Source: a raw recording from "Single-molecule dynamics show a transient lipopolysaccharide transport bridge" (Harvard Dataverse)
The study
The authors film single dye-labelled subunits (LptA, B, C, D or E) of the lipopolysaccharide (LPS) transport machine in bacteria, inferred to be live Escherichia coli. These proteins carry LPS from the inner to the outer membrane.

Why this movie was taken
It is one of many recordings of labelled LptB, the cytoplasmic ATPase of the inner-membrane complex, collected with and without arabinose induction of LptC(G153R), a mutant with disrupted binding to LptA. Here the file name indicates induction (concentration unknown). Yellow to white: LptB (tag and exact dye unknown). Blue: cell bodies from one inverted phase-contrast still taken about 25 s earlier and repeated in every frame, so it cannot show change and may be offset. TIRF lights only the cell side next to the coverslip. 150 frames, 0.10 s apart, 0 to 15.2 s of a 51 s recording; no stimulus during it. A spot-rich 30.7 µm crop, 0.080 µm per pixel, is smoothed and background-subtracted with fixed contrast, so brightness and spot counts cannot be compared between movies; the brightest objects saturate. No bleach or drift correction. Spots can vanish by bleaching, blinking or leaving the lit zone; some may be dye on the glass.

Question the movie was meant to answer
How do individual LptB spots behave over time, and do they move or stay in place, when LptC(G153R) is induced?

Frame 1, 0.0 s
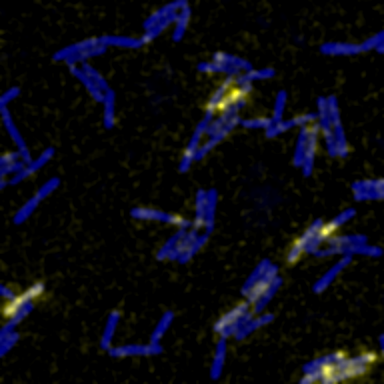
These rods, probably *E. coli*, build an outer membrane whose outer leaflet is mostly LPS, which is made at the inner membrane and must cross the periplasm. In work elsewhere, two LptB ATPases power LptF and LptG, which pull LPS from the inner membrane and pass it through LptC to a bridge of LptA, then to LptD and LptE in the outer membrane. Labelled LptB therefore reports the cytoplasmic end of this machine. A complex joined to a bridge should be held nearly still, while one without a bridge should diffuse in the inner membrane. Induced LptC(G153R), which binds LptA poorly, should favour free complexes, although any wild-type LptC still present could keep some anchored.

At the start, LptB signal differs greatly between cells: a few rods carry dense signal with intense foci, some show faint patches or single spots, and many are almost dark. Such contrast between neighbours probably reflects uneven expression or dye entry, since the dye must reach the cytoplasm, and damaged cells could take up more. Crowded foci may contain several molecules, so the sparser cells are better for following individuals. One frame cannot distinguish anchored from diffusing LptB; persistence and displacement over the next frames will.

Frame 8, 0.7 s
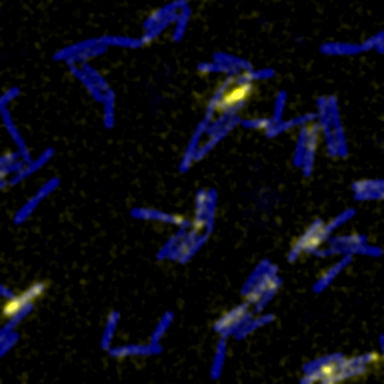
LptB shows mixed mobility over this 0.7 s. In the short rod beside the central cluster, one spot brightens and then stays within roughly 0.2 µm for several frames. A free inner-membrane complex would probably wander a few tenths of a micrometre in that time, so this LptB looks confined, perhaps through wild-type LptC still holding an LptA bridge; slow diffusion or dye on the glass remain possible. A spot near a pole of the neighbouring long rod drifts only slightly before fading by 0.5 s, which could be bleaching, blinking or departure from the lit zone.

In the crowded cells LptB rearranges faster. The two foci in the brightest central cell blur into a broad patch, then one intense focus appears by 0.6 s, while a strong focus in a rod on the right fades within about 0.3 s. Mobile complexes overlapping briefly would do this, as would blinking, so it does not prove that complexes assemble or release.

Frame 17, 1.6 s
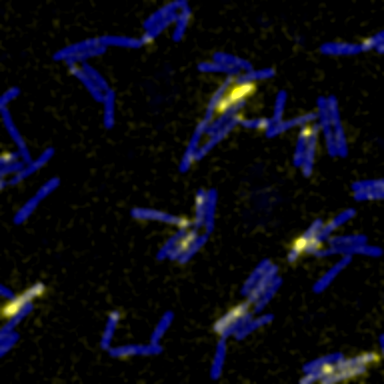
Several LptB spots hold their place while others come and go, so both confined and mobile molecules still appear to be present. The spot in the short rod beside the central cluster stays within about 0.1-0.2 µm through another 0.9 s while its brightness fluctuates, which strengthens the reading that this LptB is confined, perhaps bridge-bound through remaining wild-type LptC, though dye stuck to the glass would look the same.

In the paired rods to its right, LptB near one pole becomes a focus, dims over 1.4-1.5 s and returns at the same site by 1.6 s. That suggests blinking or an unresolved visitor at one position rather than a complex travelling along the cell. In the dense rod further down, patchy LptB gives way to a focus that shifts roughly 0.4 µm and then, from 1.2 s, stays put and intensifies; capture of a diffusing complex is possible, but overlapping molecules are equally plausible. The brightest central cell keeps redistributing its signal, gaining a second focus from 1.3 s, too crowded to assign to individuals.

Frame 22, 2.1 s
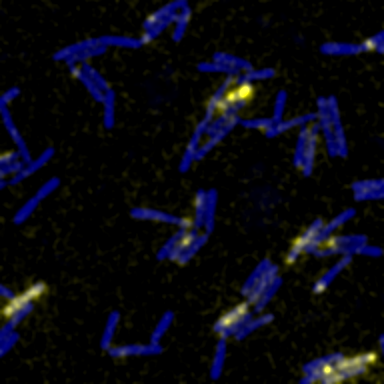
LptB again shows both behaviours, with the mobile side now clearer. In the paired rods right of the central cluster, the focus near one pole spreads within 0.1 s into a faint patch, then into dim signal along the rod, and does not re-form by 2.1 s. I would revise my earlier reading of blinking at one site: LptB diffusing away along the inner membrane now fits at least as well, as expected for a complex without a bridge, though bleaching beside other dim molecules could look similar.

The dense rod's focus holds until 1.9 s, then is largely lost while weaker LptB foci remain along that cell. Loss from a capture site or bleaching could both explain this, so the dwell alone does not establish a bridge. A better candidate for confined LptB lies in the lower-right cells, where one focus stays within about 0.1-0.2 µm for 0.5 s. Near the dense rod, LptB appears at the pole of a previously almost dark cell at 2.0 s and remains at 2.1 s, perhaps arriving by diffusion or leaving a dark state.

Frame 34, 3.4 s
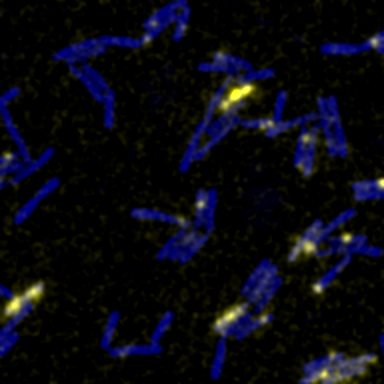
LptB still falls into confined and mobile groups, now with better examples of each. At the pole of the previously almost dark cell, LptB stays within about 0.2-0.3 µm throughout this 1.3 s, as expected if remaining wild-type LptC holds its complex to a bridge. Polar trapping or dye on the glass could also explain it. In the neighbouring rods, one LptB focus wanders gradually and then shifts faster after 3.0 s, about 1.2 µm in all. If this is one molecule, the motion fits a complex diffusing unanchored in the inner membrane, as LptC(G153R) should favour.

In the paired rods right of the central cluster, LptB forms a focus by 2.3 s at the pole opposite the one that lost its focus, about 2.6 µm away, so it is probably a different molecule and says nothing about blinking at the old site. From 2.9 s another focus sits near the original end, within roughly 0.4 µm of the earlier site, and holds to 3.4 s. The two are visible together at 2.9 s and again at 3.4 s, so they are separate molecules. The return near the original end could be the first LptB relighting or a newcomer.

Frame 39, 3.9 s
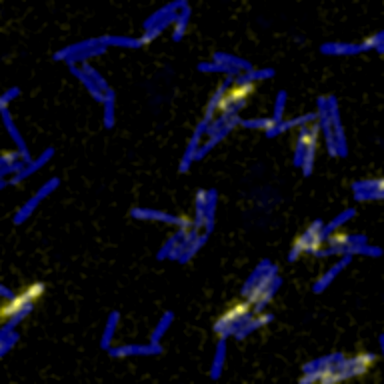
The polar LptB that had stayed put since 2.0 s disappears in one step, present at 3.6 s and gone at 3.7 s, with no other spot left in that cell. Abrupt loss after about 1.6 s looks more like a single dye bleaching or going dark than a complex diffusing off. Its dwell is therefore only a lower limit, and the loss says nothing about whether a bridge let go.

In the paired rods, LptB at the end opposite the earlier pole stays within about 0.1-0.2 µm. It blurs at 3.6 s and sharpens by 3.8 s, so confinement here now spans roughly 0.9 s, although a second molecule could have joined it.

The wandering LptB holds still until 3.6 s, is lost, and a focus returns at 3.9 s about 0.5 µm away. Fast diffusion between pauses fits, but so does replacement. The dense rod's focus jumps about 1 µm in 0.1 s, probably too fast for one membrane complex, so a swap is likelier.

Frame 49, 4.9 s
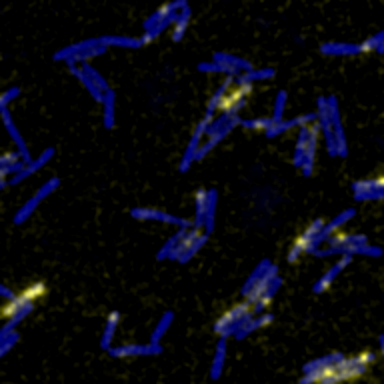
LptB reappears in the lone lower-right rod: the cell that went dark at 3.7 s shows a spot near the same pole by 4.1 s, roughly 0.5 µm from where the last one vanished. A newcomer fits, and so does the first molecule relighting after moving while dark. The spot stays within about 0.2-0.3 µm to 4.9 s, its brightness rising and falling. That suits a confined complex, perhaps bridge-bound through residual wild-type LptC, but polar trapping or a lit zone reaching only this end of the cell would match.

In the paired rods right of the central cluster, LptB creeps away from the nearer pole, about 0.6 µm between 4.1 and 4.8 s, and is lost by 4.9 s. It stays visible throughout, so hindered diffusion of one complex fits better than exchange of two, and this LptB was not held at one fixed attachment.

Among the lower-right cells, one focus fades by 4.4 s and another, about 1.2 µm away, holds from 4.6 s. Separate molecules look likelier than one hop. In the dense rod of the lower central group, an intense focus drops by 4.1 s, through bleaching, separation of overlapping molecules or departure from the lit zone.

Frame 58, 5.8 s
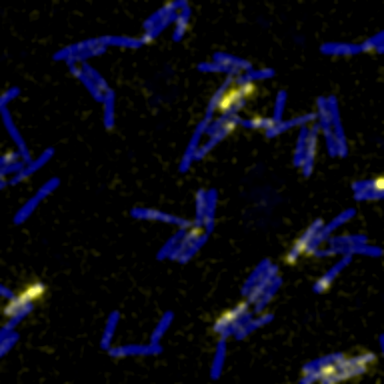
LptB in the thin rod beside the brightest central cell gives a good example of confinement: one spot stays within roughly 0.1-0.2 µm for all 0.9 s, although a second weaker spot lies along the same rod by 5.8 s. Residual wild-type LptC holding a bridge would fit, but so would other trapping. The polar LptB in the lower-right rod, there since 4.1 s, fades almost completely by 5.7 s and is back near the pole at 5.8 s, so blinking or a replacement molecule could make this look like one long dwell.

LptB-like signal also flickers once off the cells: a spot about 1 µm outside the upper rods appears at 5.1 s and is nearly gone at 5.2 s. Dye landing on the glass or drifting past can therefore mimic a brief spot, but nothing else appears in the open space between cells during this interval, so it should explain few of the spots on cells. A lone polar spot in the lower-left rod vanishes between 4.9 and 5.1 s. In the right-hand edge cell, LptB signal drops by 5.1 s and then builds to an intense focus by 5.8 s, more likely several molecules overlapping than one complex assembling.

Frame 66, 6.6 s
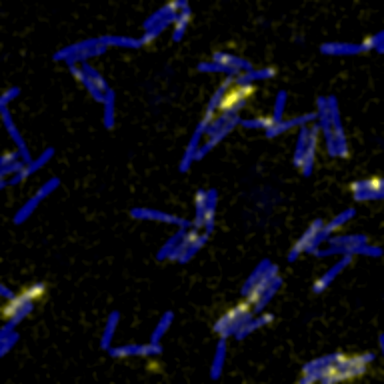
LptB keeps appearing at cell poles and holding there. At the far pole of the upright paired rods on the right, a spot stays within about 0.1-0.2 µm from 6.3 to 6.6 s; another does so near a pole of the central lower rods. Residual wild-type LptC could anchor such complexes to bridges, though polar trapping or adhering dye remains possible.

In the thin rod beside the brightest central cell, the spot I followed earlier weakens after 5.8 s, while its neighbour about 1 µm away holds from 5.9 to 6.6 s. Two molecules fit better than one moving. In the dense rod among the lower-right cells, separate foci give way to diffuse LptB by 6.5 s, consistent with free membrane diffusion or loss of the brighter molecules.

The right-hand edge cell's focus collapses at 6.2-6.3 s and returns by 6.6 s, favouring overlap or blinking over assembly. Off-cell spots at 6.6 s again show that stray dye is occasionally present.

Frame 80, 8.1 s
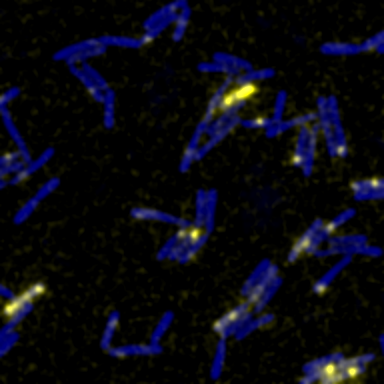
LptB near the coverslip shows slow movement as well as confinement. In the thin rod running from the brightest central cell toward the paired rods, one spot creeps along the cell by small steps, mostly in one direction, covering about 0.7 µm by 8.1 s and brightening briefly near 7.1 s. Such creep is slower than I would expect of a free complex, so this LptB may be hindered, or may alternate between free movement and brief bridge contacts. Overlapping molecules could also shift the apparent position.

In the neighbouring paired rods, LptB near one pole stays within about 0.3 µm throughout. That suits anchoring through residual wild-type LptC, polar trapping or adhering dye. The polar spot in the upright pair is gone by 6.8 s and back by 7.5 s, then shifts about 0.3 µm, so its earlier hold was not one continuous sighting.

In the lower-right cells, LptB becomes a clear spot at 7.3 s and stays nearly in place as it fades. The off-cell spot is gone by 6.8 s, as transient dye would be.

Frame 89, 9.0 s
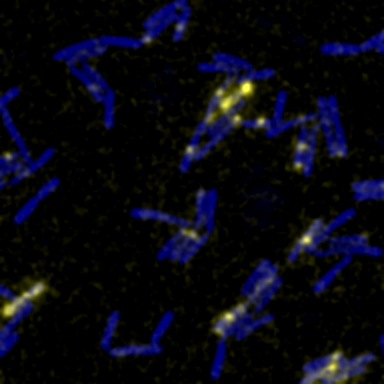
LptB in the thin rod stops creeping and holds within about 0.2 µm for all 0.9 s. Hindered movement followed by a pause could reflect a bridge contact through residual wild-type LptC, though trapping is equally possible. From 8.6 s a second LptB holds beside it, near that rod's junction with the neighbouring rods.

In the lower-right cells, LptB instead shifts about 0.6 µm toward a rod's outer pole by 8.7 s and is gone at 8.8 s. This suits slow membrane diffusion ended by bleaching or blinking. The focus that then forms in the adjoining dense rod is nearly 3 µm away, so it is probably a different molecule.

In the paired rods, polar LptB dims from 8.3 s without disappearing, then brightens again by 8.7 s within about 0.3-0.4 µm of its old position, so one molecule that dims and wanders slightly fits at least as well as replacement. A second LptB appears about 1.4 µm farther along from 8.6 s and holds, so two molecules now share this rod. The lower-right rod's polar LptB is lost by 8.3 s and is still absent at 9.0 s.

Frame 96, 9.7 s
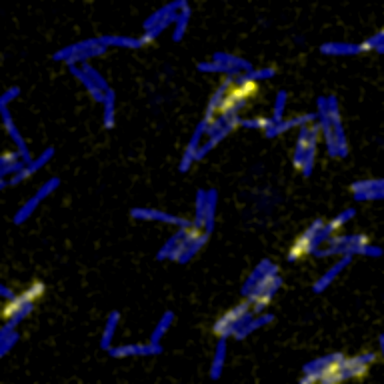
LptB in the thin rod now gives the strongest case for confinement so far: its spot stays within about 0.1 µm for another 0.7 s, bringing the pause after its creep to roughly 1.6 s. A free inner-membrane complex would probably have strayed several tenths of a micrometre. Residual wild-type LptC holding a bridge fits, though the earlier creep argues only against permanently stuck dye, not against other trapping. The LptB beside it, near the rod junction, is less firmly held: it slides roughly 0.5 µm away from the thin rod as it dims, and is nearly lost by 9.7 s, so hindered diffusion followed by bleaching or blinking is likely.

In the paired rods, the LptB farther from the pole almost vanishes at 9.4 s and returns at the same site at 9.5 s, favouring blinking of a confined molecule over exchange. The polar spot persists.

In the lower-right dense rod, LptB blurs at 9.1 s and refocuses about 1 µm nearer the outer pole by 9.4 s, through diffusion or replacement. In the rod beside it, LptB that went dark at 8.8 s is back from 9.1 s within about 0.2-0.3 µm of where it was lost, then drifts only 0.2-0.3 µm, as a blinking, slowly moving molecule would. The lone rod's pole also flickers back on at 9.2-9.3 s.

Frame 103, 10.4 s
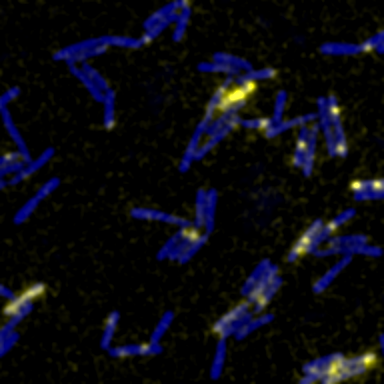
LptB is now behaving as though repeated blinking at fixed sites explains many of its comings and goings. In the thin rod, the confined spot weakens and is lost at 10.0 s, then returns by 10.2 s within about 0.1-0.2 µm. A free complex would rarely come back so precisely, so one confined LptB going dark fits best, perhaps bridge-bound through residual wild-type LptC. A shared trapping site refilled by another molecule remains possible.

In the paired rods, the LptB farther from the pole likewise fades by 10.2 s and reappears near its old site at 10.4 s, whereas the polar spot dims sharply after 10.1 s and remains only faintly visible at its pole.

The upright pair gains LptB near one end at 9.9 s and near the other by 10.2 s. The two sit about 3 µm apart in one rod and stay within roughly 0.3 µm, so they are separate hindered molecules. In the right-hand edge cell, polar LptB flickers before strengthening, with a second spot about 1.7 µm along the same rod.

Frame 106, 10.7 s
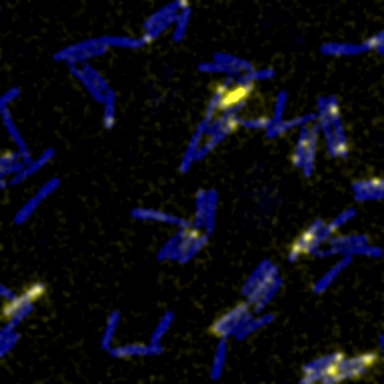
LptB keeps holding at several sites while signal elsewhere switches quickly. In the upright pair, the spots at the two ends stay within about 0.1-0.2 µm for another 0.3 s, lengthening both dwells. Anchoring through residual wild-type LptC would do this, as would polar trapping.

Other LptB fades without visibly moving off. In the right-hand edge cell, the intense polar focus collapses within 0.1 s and does not return, while its neighbour along the same rod dims and recovers in place. Bleaching or blinking fits better than one complex hopping between them. In the paired rods, both spots stay at their sites: the one farther from the pole dims somewhat by 10.7 s as the polar one brightens, so the two fluctuate independently.

The lower-right dense rod's focus near its outer pole is intense again at 10.5-10.6 s; by 10.7 s the stronger focus lies about 1.2 µm inward. Weaker signal occupied both places throughout, so redistribution among several LptB molecules is likelier than one jump.

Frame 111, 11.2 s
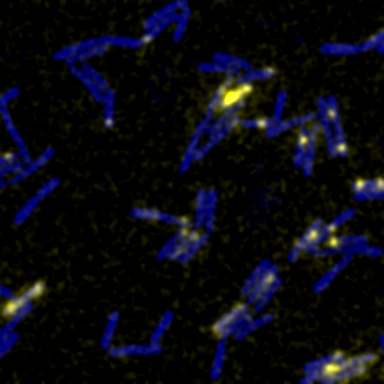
LptB mostly goes dark and relights in place over this 0.5 s, so confinement with blinking again explains more than travel along cells. In the thin rod, the spot brightens from 10.9 s within about 0.1-0.2 µm of its earlier site. In the upright pair, one end spot dims from 10.8 to 11.0 s and recovers there, while its partner shifts only about 0.3 µm. Residual wild-type LptC holding bridges would fit, as would other trapping.

In the right-hand edge cell, polar LptB is back by 11.0 s, so its collapse by 10.7 s was not a lasting loss. It now shines alongside its neighbour, confirming separate molecules. Both then shift about 0.3 µm the same way along the rod and stay roughly 1.6 µm apart, so a small movement of the cell could contribute as well as diffusion of each complex.

In the rods among the lower-right cells, two LptB spots about 2.5 µm apart light up at 10.8 s. The one at the far pole occupies a site that was lit until 10.3 s, so it is probably a relighting or revisited position, and it fades by 11.0 s. The other dims, then relights at nearly the same site by 11.2 s. In the paired rods, polar LptB fades while the inner spot strengthens, shifting only about 0.2-0.3 µm and staying visible, so it is probably the same molecule.

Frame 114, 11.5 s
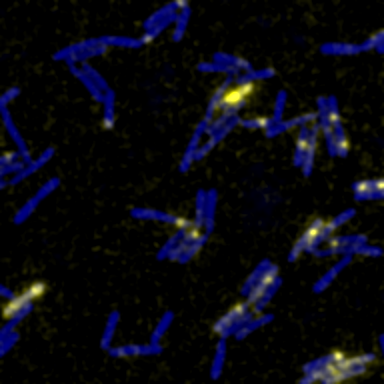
LptB in the sparse cells stays confined over this 0.3 s. The thin-rod spot remains within about 0.1 µm, and both end spots in the upright pair persist, each shifting about 0.3 µm. The inner spot of the paired rods, continuously visible, also moves about 0.3 µm but stays close to its site, so hindered motion fits. Residual wild-type LptC joining these complexes to bridges is one explanation, but a few frames cannot separate a bridge from slow diffusion or other trapping.

In the lower-right cells, one LptB spot dims by 11.3 s without leaving its site, more like blinking or loss of an overlapping molecule than release. The crowded cells below lose their strong focus in steps from 11.3 s, leaving patchy LptB, while a smaller focus about 1.2 µm away brightens by 11.5 s. That focus was already faintly present, so separate molecules are likelier than transfer, although local dispersal of free complexes may contribute.

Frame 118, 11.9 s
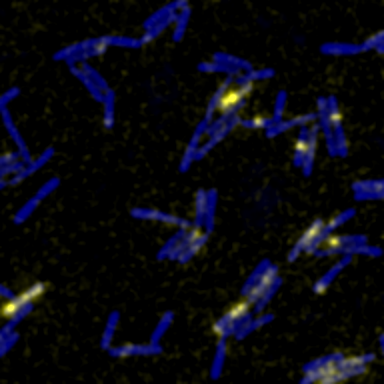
LptB in the right-hand edge cell goes dark in two steps: the focus nearer the pole collapses between 11.7 and 11.8 s, and its neighbour follows by 11.9 s. Neither visibly moves off, so bleaching or blinking fits better than release from bridges. In the upright pair, LptB near the lower end likewise weakens at 11.8 s and is lost by 11.9 s, while its partner blurs, then refocuses within about 0.3 µm.

In the thin rod, LptB shifts roughly 0.3-0.4 µm toward the brightest central cell, mainly from 11.6 to 11.8 s, and stays visible. The shift runs the same way as its creep before 8.1 s and follows a long spell of wandering within a few tenths of a micrometre. That fits hindered diffusion between pauses better than one permanent attachment, and argues against fixed dye.

The lone rod below the lower-right cells regains LptB from 11.6 s, and the spot slides about 0.4 µm toward the pole by 11.9 s. In the cells above it, two LptB spots over 2 µm apart coexist before one vanishes and the other strengthens, so they are separate molecules.

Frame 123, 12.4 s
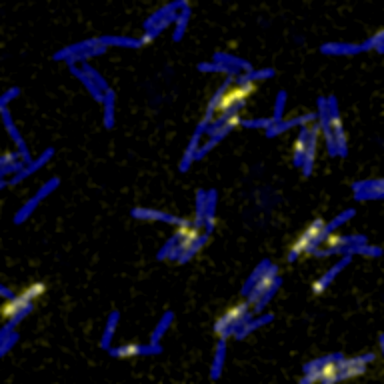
LptB in the thin rod ends its long dwell abruptly: the spot is present at 11.9 s and gone at 12.0 s, when another appears nearly 2 µm away, where that rod meets the cells beneath the brightest one. That step is too fast for a membrane complex, so bleaching or blinking beside a different molecule is likelier than release from a bridge. The new LptB stays within about 0.2 µm to 12.4 s, near where one held and dimmed by 9.7 s, so this junction may repeatedly trap LptB.

In the upright pair, LptB creeps about 0.4-0.5 µm along its rod while dimming, favouring hindered diffusion over fixed attachment. In the rods joined end to end near the bottom, LptB lights up by 12.0 s part-way along one rod and begins to move, about 0.25 µm by 12.4 s, while a dim spot beside it stays fixed. The inner spot of the paired rods dims at 12.1 s and relights in place, as a confined blinking molecule would. Polar LptB in the lone lower-right rod persists within about 0.3 µm; residual wild-type LptC could anchor it, but so could polar trapping. An off-cell spot at 12.4 s shows that stray dye still appears occasionally.

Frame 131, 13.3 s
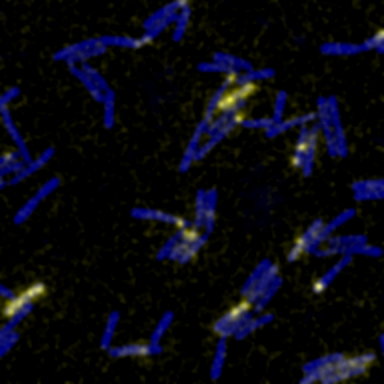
LptB travels along one cell while it relights at fixed sites in others. In the rods joined end to end near the bottom, the spot that lit up at 12.0 s moves steadily along its rod, about 1 µm between 12.4 and 13.3 s, visible almost throughout, while a dim spot in the same rod stays put. Its steps are small enough for ordinary inner-membrane diffusion, so a complex without a bridge fits, as LptC(G153R) should favour.

At the pole of the lone lower-right rod, LptB dims by 12.8 s, is dark through 13.0 s, then returns at 13.2 s within about 0.1-0.2 µm. A blinking molecule held in place fits best, perhaps bridge-bound through residual wild-type LptC, although polar trapping or refilling of the site remains possible. In the paired rods, the inner LptB dims at 12.5 s, recovers quickly and stays within about 0.3 µm; a second molecule joins it from 13.1 s, roughly 1.2 µm away near the pole.

At the junction by the brightest central cell, LptB dims briefly at 13.0 s and shines again by 13.1 s, having drifted only about 0.3 µm since 12.4 s, so one continuous dwell remains likely. The creeping LptB in the upright pair is lost by 12.8 s. The intense focus in the bottom dense cells weakens from 12.9 s, through bleaching, blinking or dispersal of overlapping molecules.

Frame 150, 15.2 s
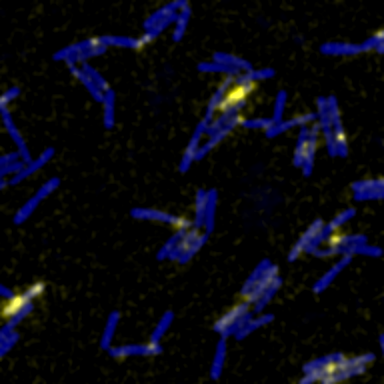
Two LptB molecules in the paired rods converge until they can no longer be told apart. Spots about 1.2 µm apart at 13.3 s close to roughly 0.7 µm by 13.9 s and overlap from 14.0 s; a single intense focus sits near the inner one at 14.3-14.6 s. It then dims by 14.8-14.9 s, is brighter again at 15.0 s and is faint by 15.2 s. Hindered diffusion into optical overlap, followed by bleaching or blinking of one and then the other, would do this; it is not evidence of complexes binding each other.

In the rods joined end to end near the bottom, the LptB that has been travelling since 12.0 s pauses within about 0.3 µm until 14.8 s, then shifts some 0.7 µm to the cell junction by 15.0 s, about 1.9 µm from where it started. One complex alternating between diffusion and pauses fits; brief contact with a bridge held by residual wild-type LptC could cause the pause, but so could any obstacle, and a swap at the last, faster step cannot be excluded.

LptB brightens in the thin rod by 14.6 s and is lost by 15.2 s. Polar LptB in the lone lower-right rod fades in place and is gone from 14.6 s. The upright pair gains a spot by 14.9 s that shifts only about 0.3 µm, with another briefly near the rod's opposite end.

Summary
In work elsewhere, LptB ATPases power LptFG, which pull LPS from the inner membrane and pass it through LptC to an LptA bridge leading to the outer membrane. LptC(G153R) should weaken that link and leave complexes free to diffuse.

Throughout the movie, LptB signal was dense in a few rods and sparse in most. LptB at the lone lower-right rod's pole stayed put from 2.0 s and vanished in one step by 3.7 s, while a neighbouring focus wandered about 1.2 µm by 3.4 s. In the paired rods, LptB crept about 0.8 µm from 3.0 to 4.9 s. In the thin rod, it crept about 0.7 µm by 8.1 s, lingered within a few tenths of a micrometre, then shifted 0.3-0.4 µm farther the same way near 11.6-11.8 s. LptB in the upright pair crept about 1 µm from 10.7 to 12.7 s. The longest journey was in the bottom rods, about 1.9 µm from 12.0 to 15.2 s. Many spots dimmed or disappeared and relit nearby, including polar LptB in the lone rod at 13.2 s. LptB therefore showed confined, creeping and mobile behaviour, with dye blinking or bleaching probably producing many disappearances.

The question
The movie answers this partly. Many LptB spots linger within about 0.1-0.3 µm for 0.5-2 s, yet few are truly fixed: the median tracked spot moved about 0.28 µm in 0.5 s, against under 0.1 µm for two stationary objects in the same field. Lingering is clearest in the thin rod at 8.1-9.7 s and the lone rod's pole at 2.0-3.6 s; movement is clearest at 2.1-3.4 s, 6.6-8.1 s and 12.0-15.2 s. Holding spots such as these spread at roughly 0.04-0.06 µm²/s along the cell and the farthest travellers at 0.16-0.23, compared with 0.13-0.4 µm²/s reported for two other inner-membrane proteins [PMC4276291]. Stray dye should explain few spots, because almost none appear between cells, although dye could still adhere to cells or to glass beneath them.

Confinement alone does not show a bridge: TonB, another inner-membrane protein, was confined to regions about 0.27 µm in radius in other work [PMC5147803]. Dwell ends do not report release, because bleaching, blinking and replacement look alike, and fast molecules may blur into background. Tracked the same way, three induced movies gave median 0.5 s displacements of 0.28-0.30 µm and two uninduced ones about 0.36 µm, a gap that shrank for brighter spots. These few movies therefore show no sign that induction freed visible LptB, but crowding, blurring and label density prevent a firm comparison. Nothing here shows whether wild-type LptC anchors the confined spots.

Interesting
1. In the lone lower-right rod, LptB repeatedly lights up near one pole (2.0-3.6, 4.1-8.2, 9.2-10.2 and 11.6-14.4 s) and almost never elsewhere. The pole might retain complexes, or only that end may lie in the lit zone. Confidence is high for the pattern, low for retention. A membrane dye imaged in the same TIRF field would separate these. By contrast, the spot at the upper rods' junction is one object that stays fixed and lit for all 15.2 s, more like adhering dye or an aggregate than returning LptB.

2. Some LptB alternates between creep and pause: in the thin rod (6.6-11.8 s) and along the bottom rod (12.0-15.2 s), averaging about 0.5 µm/s while moving. One complex might switch between hindered diffusion and brief bridge contacts. Confidence is moderate for intermediate mobility, low for bridge contacts, since ordinary diffusion can produce such runs by chance. Two-colour LptB-LptA tracking, or LptA depletion, would test it.

3. A few rods remain much brighter than their neighbours from 0 to 15.2 s. This could reflect LptB expression, dye entry or membrane damage. Confidence is high for the contrast, low for its cause. A viability stain, an untagged-strain dye control and measurement of LptB per cell would separate these.

